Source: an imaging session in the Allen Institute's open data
# Paid for noise: motor cortex when reward barely depends on the chosen neuron

A mouse was asked to bring a water spout to her mouth by activating one neuron in her motor cortex. She succeeded on the first 48 trials in a row, then failed on 19 of the next 43. This looks like mastery followed by fatigue, but the neuron had little to do with either. It produced only 30 clear calcium transients in 17 minutes, and 55 of the 72 rewards came on trials without one. The spout was carried forward mostly by noise in the measurement of the cell's resting glow, and it fell short when that reading sagged.

The session therefore shows superficial motor cortex receiving rewards it did little to earn, at first reliably and then unreliably. The chosen neuron did not become more active. A different set of 24 slowly fluctuating cells rose and fell with the course of the trial and changed its response to water as the session went on.

## The circuit and the task

Layer 2/3 of motor cortex contains sparsely firing excitatory neurons, connected to each other and regulated by several kinds of inhibitory interneuron. A brain-computer interface lets the experimenter decide which of these cells matters. The fluorescence of one "conditioned neuron" is read continuously, and whenever it exceeds a threshold the spout advances. Each trial starts with the spout withdrawing and a tone sounding. If the spout arrives within 10 seconds, a lick releases water and the trial is a hit. Otherwise it is a miss.

In published work with this task, mice learned within minutes. The conditioned neuron's activity roughly doubled by trial 40 while most neighbours changed little, and brief bursts produced most of the spout's travel in the last second before reward (Daie and colleagues, bioRxiv 2026, PMC12991118).

Here, 227 cells were followed at 58 images per second in the primary motor cortex of a seven-month-old female. They lay only 112 micrometres deep, probably near the top of layer 2. The calcium indicator was presumably delivered by virus, and the records do not say which cell types carried it. The 91 completed trials were flanked by two to three minutes of rest. The experimenter's note reads "dense expression, no learning".

Most cells were quiet, with a median of about one transient per minute. A transient is a sharp rise in fluorescence that probably marks a burst of spikes; single spikes may go unseen. Response sizes below are percentages of a cell's resting fluorescence.

## 1. The conditioned neuron could move the spout, but seldom did

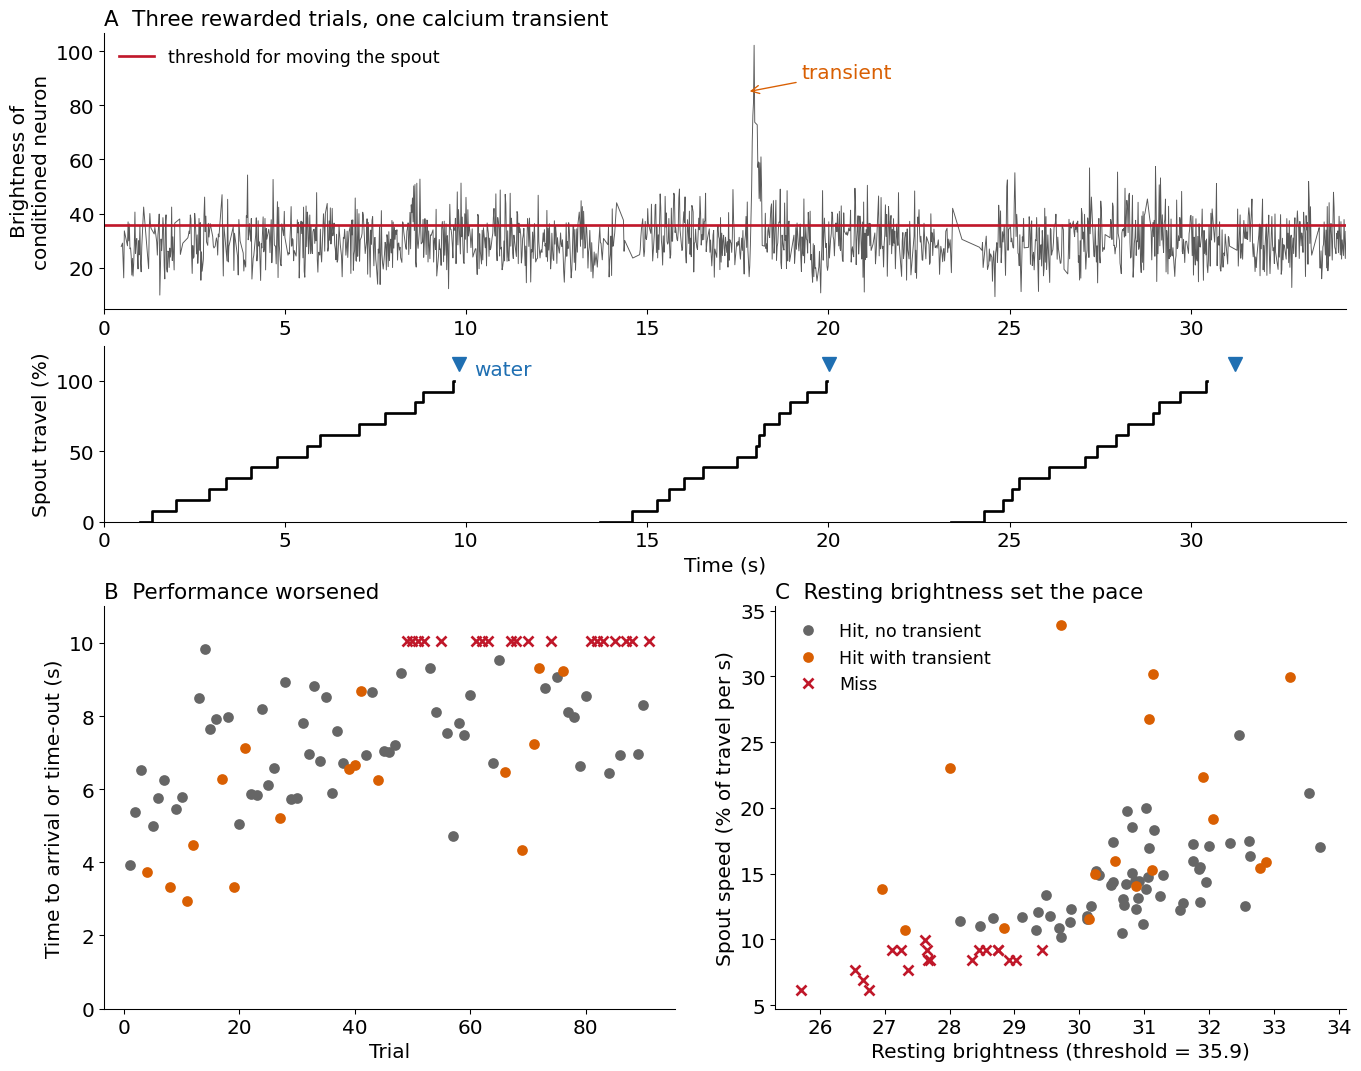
The connection from cell to spout worked. The neuron's transients were large, typically 125% above rest, and while they lasted the spout moved almost three times as fast as usual. All 17 trials that contained a transient were hits.

But transients filled only 2% of the session, and together with the half second after them they accounted for 7.5% of the spout's travel. The rest came from a threshold that sat inside the noise (panel A). Between transients, 21% of the readings exceeded it. Consecutive readings were almost unrelated (correlation 0.11), as expected of photon noise and unlike calcium signals, which last for many images. During the rest before the task, with nothing to earn, 29% of readings were already above the same threshold. The spout accordingly crept in at a fairly steady pace, covering only a fifth of its path in the final second.

A low threshold is not itself unusual. The published study set it at the cell's median resting brightness, but chose neurons that were among the most active in the field.

This neuron showed no sign of being recruited. It produced 1.6 transients per minute while it controlled the spout and 2.2 per minute between trials, a difference within chance. The four quarters of the session held 12, 6, 7 and 5 transients. Its trend in activity over the first 40 trials was flat, and lower than that of 81% of the cells.

A likely reason is that there was little to reinforce. Learning of this kind is thought to need reward to follow firing more reliably than it follows silence. For the first 48 trials both were rewarded every time, and firing merely brought the water somewhat sooner. One session cannot prove that this prevented learning, since a neuron that fires so rarely may be hard to train under any threshold.

## 2. Failure followed a small drop in measured resting brightness

The spout first slowed when the gain of the interface was cut by about a third, between trials 12 and 15. Median travel time rose from 5.2 to 7.0 seconds, which left less room before the deadline (panel B). Misses began at trial 49 with no further recorded change in the settings.

What separated misses from hits was the neuron's brightness between transients, as the interface measured it. On misses it was 10% lower, enough to halve the share of readings above threshold, from 25% to 13%. Across the 74 trials without a transient, resting brightness predicted spout speed with a rank correlation of 0.84 (panel C). Most misses were narrow, with the spout typically 85% of the way in.

The cause was probably optical. The whole field dimmed by about 8% between the early and late trials, though it was no dimmer on misses than on late hits. The brightness of other structures in the image predicted the neuron's measured resting level on held-out trials (correlation 0.68). When the same neuron was outlined afresh in the stabilised images, its resting level was unrelated to the interface's reading and differed by only 1% between hits and misses. This argues against a real fall in its calcium, and suggests that the cell drifted within the outline that the interface was reading.

The mouse had not given up, although late in the session she licked ahead of the reward only half as much. She collected every available reward, with a median delay after the spout's arrival of 0.17 seconds early in the session and 0.28 seconds late. Nor had the cortex gone quiet: its transient rate rose from 1.2 to 1.5 per cell per minute.

## 3. Most cells that seemed suppressed by drinking were moving out of focus

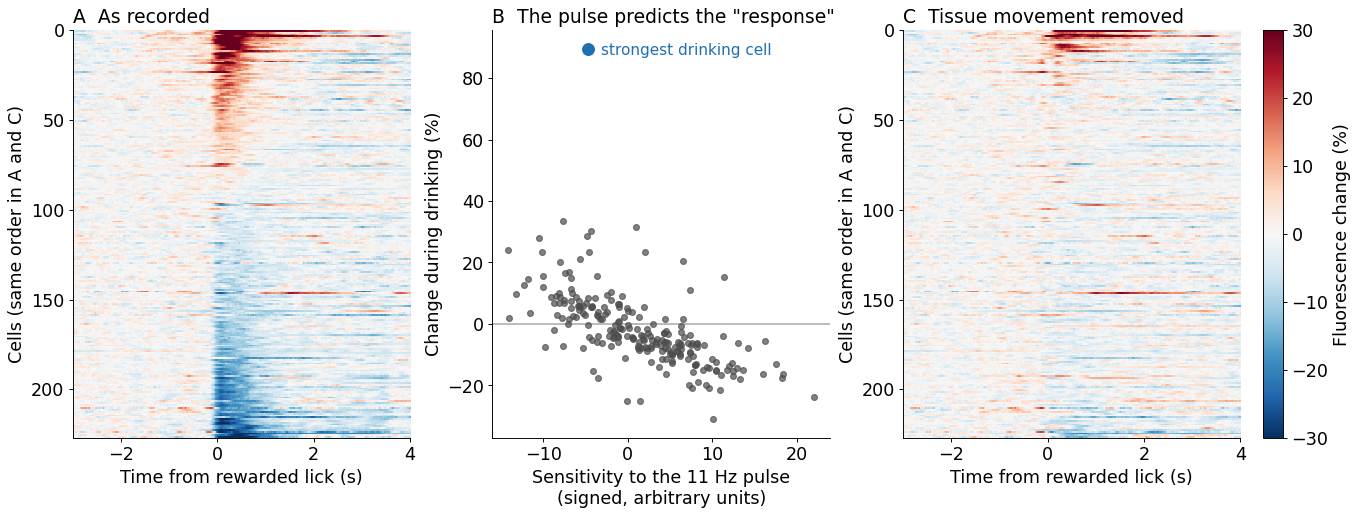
At first sight, drinking engaged most of the circuit. In the second after reward, 65 cells brightened and 109 dimmed, together 77% of the population (panel A). That would suggest a strongly excited minority imposing widespread inhibition.

The timing does not fit. The population pattern went from a tenth to nine tenths of its full size in about 90 milliseconds, just before the tongue touched the spout, and dimming appeared as abruptly as brightening. A cell that stops firing fades only as its calcium clears.

The tissue offered a test. It vibrated slightly at 11 cycles per second, probably with the heartbeat. Each beat brightens cells that it pushes into the focal plane and dims those it pushes out. A cell's sensitivity to this pulse, measured while the mouse was not licking, predicted its apparent drinking response (rank correlation −0.74, where the sign only reflects the direction of movement; panel B). Sensitivity to the slow drift in focus predicted it equally well. Licking is a recognised cause of such brain movement (Journal of Physiology 2020, PMC7318612).

With the movement taken out, about 16 cells (7%) remained excited and about 30 (13%) remained suppressed (panel C). The suppression was weak, with a median of 6%. The correction could remove real activity that closely follows licking and could leave some artefact behind, so these counts are rough.

About eight cells reliably gained transients. Most fired too rarely for a loss to show in any one of them, but together the cells not excited by drinking slowed from about 1.5 transients per minute before reward to 1.0 between one and three seconds after it. They did so whether licking moved them into or out of focus. Reward thus brought a small excited group and a mild lull in the rest, which could reflect either inhibition or the end of the mouse's efforts.

## 4. A few cells carried drinking, and one was as good as the whole field

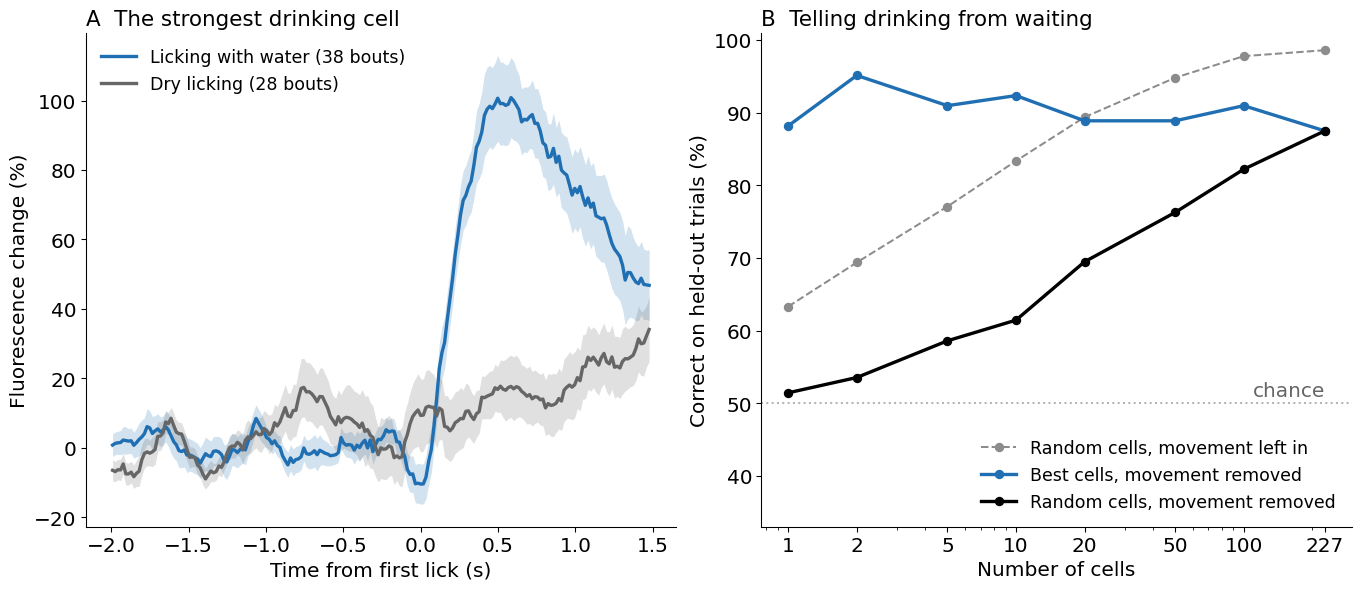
One neuron stood far above the others. It brightened on 71 of 72 rewards, nearly doubling its fluorescence at a peak 0.6 seconds after the first rewarded lick. The next strongest cell's response was less than half as large.

Tongue movement alone did not drive it well. The mouse sometimes licked the approaching spout before water was available. Those dry bouts raised the cell by 10% over the first second, against 71% for rewarded bouts (panel A). Dry bouts needed a longer reach and were shorter, but the gap remained among bouts of four to six licks (10% against 67%, with only eight dry bouts). A second cell also favoured rewarded bouts, but it brightened before the tongue reached the water, so it probably reflects how the mouse licked. A third responded about equally to both (20% and 23%). This small group may thus mix cells tied to licking with at least one tied to water in the mouth, swallowing or reward itself.

On held-out trials, the best single cell told a second of drinking from a second of waiting 88% of the time, and the best two reached 95% (panel B). Cells picked at random did much worse: 61% for ten, 76% for fifty and 88% for all 227. Without the star cell, the remainder still reached 83%. Judged by these calcium signals, one or two well-chosen cells say as much about drinking as a hundred or more indiscriminate ones.

With tissue movement left in, twenty random cells reached 89%, and even the conditioned neuron reached 75%. After correction the conditioned neuron was at chance.

## 5. Twenty-four slow cells rose and fell together, and one did the opposite

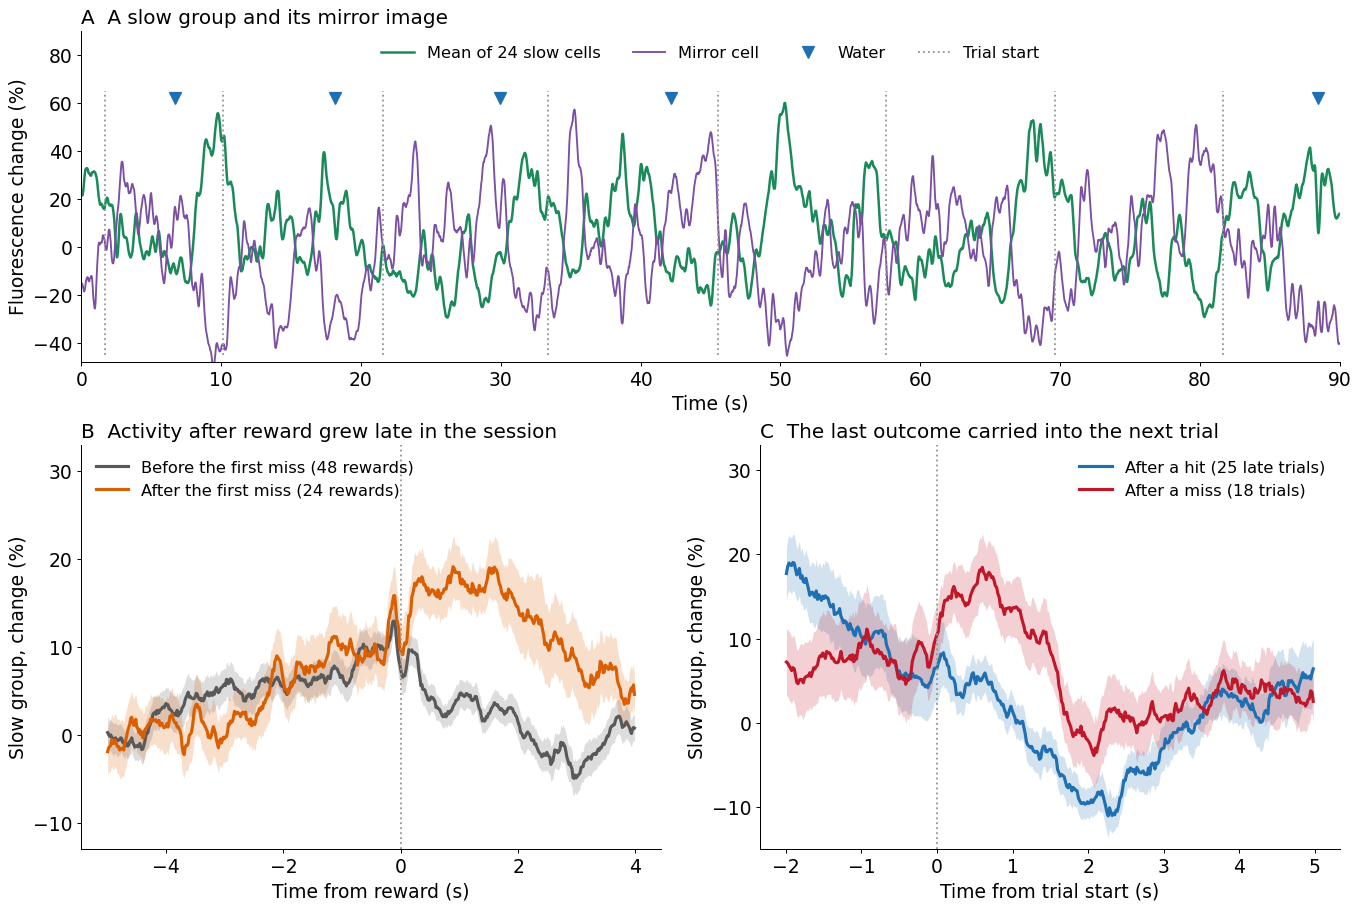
Most pairs of cells were nearly independent, with an average correlation of 0.01. Twenty-four cells, 11% of the population, formed an exception, though the group had no sharp edge. Their fluorescence swelled and sank over seconds, with an average pairwise correlation of 0.27. Twenty of them were picked out independently in both halves of the session. They were also coupled, more weakly, during rest before the task (0.15) and after it (0.08), when other pairs averaged 0.02. Nearly half of the cells excited by drinking were members. The conditioned neuron was not.

One further cell was their mirror image, tending to fall when they rose (correlation −0.64; panel A). No other cell came close to this. Its opposition was much weaker at rest, about −0.2.

Tissue movement is an unlikely source. Eleven members brightened with a given shift in focus and thirteen dimmed, yet all fluctuated in the same direction. The group's swings were about four times those of the surrounding mesh of axons and dendrites. The mirror cell's surroundings barely dimmed with it, which argues against the shadow of a dilating blood vessel.

The group had a loose rhythm within the trial. It sank to a low point about two seconds after the tone, then climbed from that low by an average of 9 percentage points before the trial ended, rising on 68 of 91 trials. The mirror cell fell by 14 points. The climb was not reliable on misses, and it was no gauge of the spout's distance. Away from licks, the group peaked four to five seconds after the tone and then sagged while the spout was still approaching. Elapsed time predicted it at least as well as the spout's position did, and its high level at the end of hits probably goes with licking.

Continuous, strongly shared activity suggests a common input related to arousal or small movements. Interneurons that express vasoactive intestinal peptide (VIP) are known to follow arousal and to respond to reward across the cortex, including motor cortex (eLife 2022, PMC9683790). They also suppress somatostatin interneurons, which inhibit them in return (eLife 2020, PMC7591255). It is tempting to see VIP-like cells in the group and one of their targets in the mirror cell. That is a guess, because nothing here identifies cell types or connections.

## 6. The slow group was more active after late rewards and after misses

While every trial was a hit, the group relaxed once water arrived. From half a second to three seconds after reward it stood just 1% above its usual level. After misses had begun, the same reward held it at 15% (p < 0.001; panel B). All 24 cells shifted in this direction, and the effect was present with or without the movement correction. It was selective: the other cells shifted by less than one point on average, and the strongest drinking cell responded as before (70% early, 74% late). The mouse made about the same number of licks per reward, 7.6 early and 7.4 late.

The immediately preceding trial mattered too. Among the late trials, the group stood at 14% in the first 1.5 seconds of a trial that followed a miss, and at 2% after a hit (18 and 25 trials, p = 0.004; panel C). The two levels crossed about a second before the tone, and they converged again by three seconds after it. This was one of several time windows examined, and no cell showed the effect reliably by itself.

One reading is that a fully expected reward causes little arousal, whereas an uncertain reward, or a new chance after failure, causes more. There are real rivals. All the misses came late, and a gradual change with time or thirst fits about as well as a step. Trials with more licking had larger responses, so unrecorded face or body movements could contribute. The next trial began 2 seconds after a miss but 3.5 seconds after water, when the group may simply have been recovering from its response. What the session establishes is that these cells treated the same reward differently early and late, while the neuron meant to be trained gained no activity.

## 7. Population bursts often came with apparent body movement

On 22 occasions, more cells were active at once than independent firing would allow. Each episode lasted a few seconds and recruited a median of 35 cells, at most 71, against about 13 in an ordinary stretch of the same length. Together they took up 7% of the time and contained 19% of all transients.

About two thirds of them coincided with a large shift of the tissue in the direction opposite to that caused by licking. Only 20% of randomly chosen intervals contained such a shift. The likeliest cause is a change of posture or a limb movement, though body movement was not measured. During these shifts the transient rate rose from 1.2 to 3.1 per cell per minute. Better focus inflates that figure, but even cells that the shift made dimmer produced 1.6 times as many transients, so part of the rise is probably real firing.

Roughly 50 cells showed reliably more transients at these moments. Four fifths of them were cells that the shift brought into better focus, so their number is probably an overestimate. The conditioned neuron joined 3 of the 22 episodes, about as many as the average cell. If the mouse was trying out movements to summon the spout, they gave the one cell that counted no special drive.

## What the session suggests

In this one field in one mouse, superficial motor cortex carried three kinds of signal, in partly overlapping sets of cells. A few cells reported drinking, many fired more during apparent body movements, and a slow coupled group varied with the course of the trial and its recent outcomes. The conditioned neuron stood out in none of them.

Seventy-two rewards were not enough to make it more active, even though other cells in the same field clearly registered them. This fits the idea that a broadcast reward signal can shape a particular neuron only when that neuron's firing makes a dependable difference to the outcome. The test would be to train the same cell again with the threshold set above the noise.

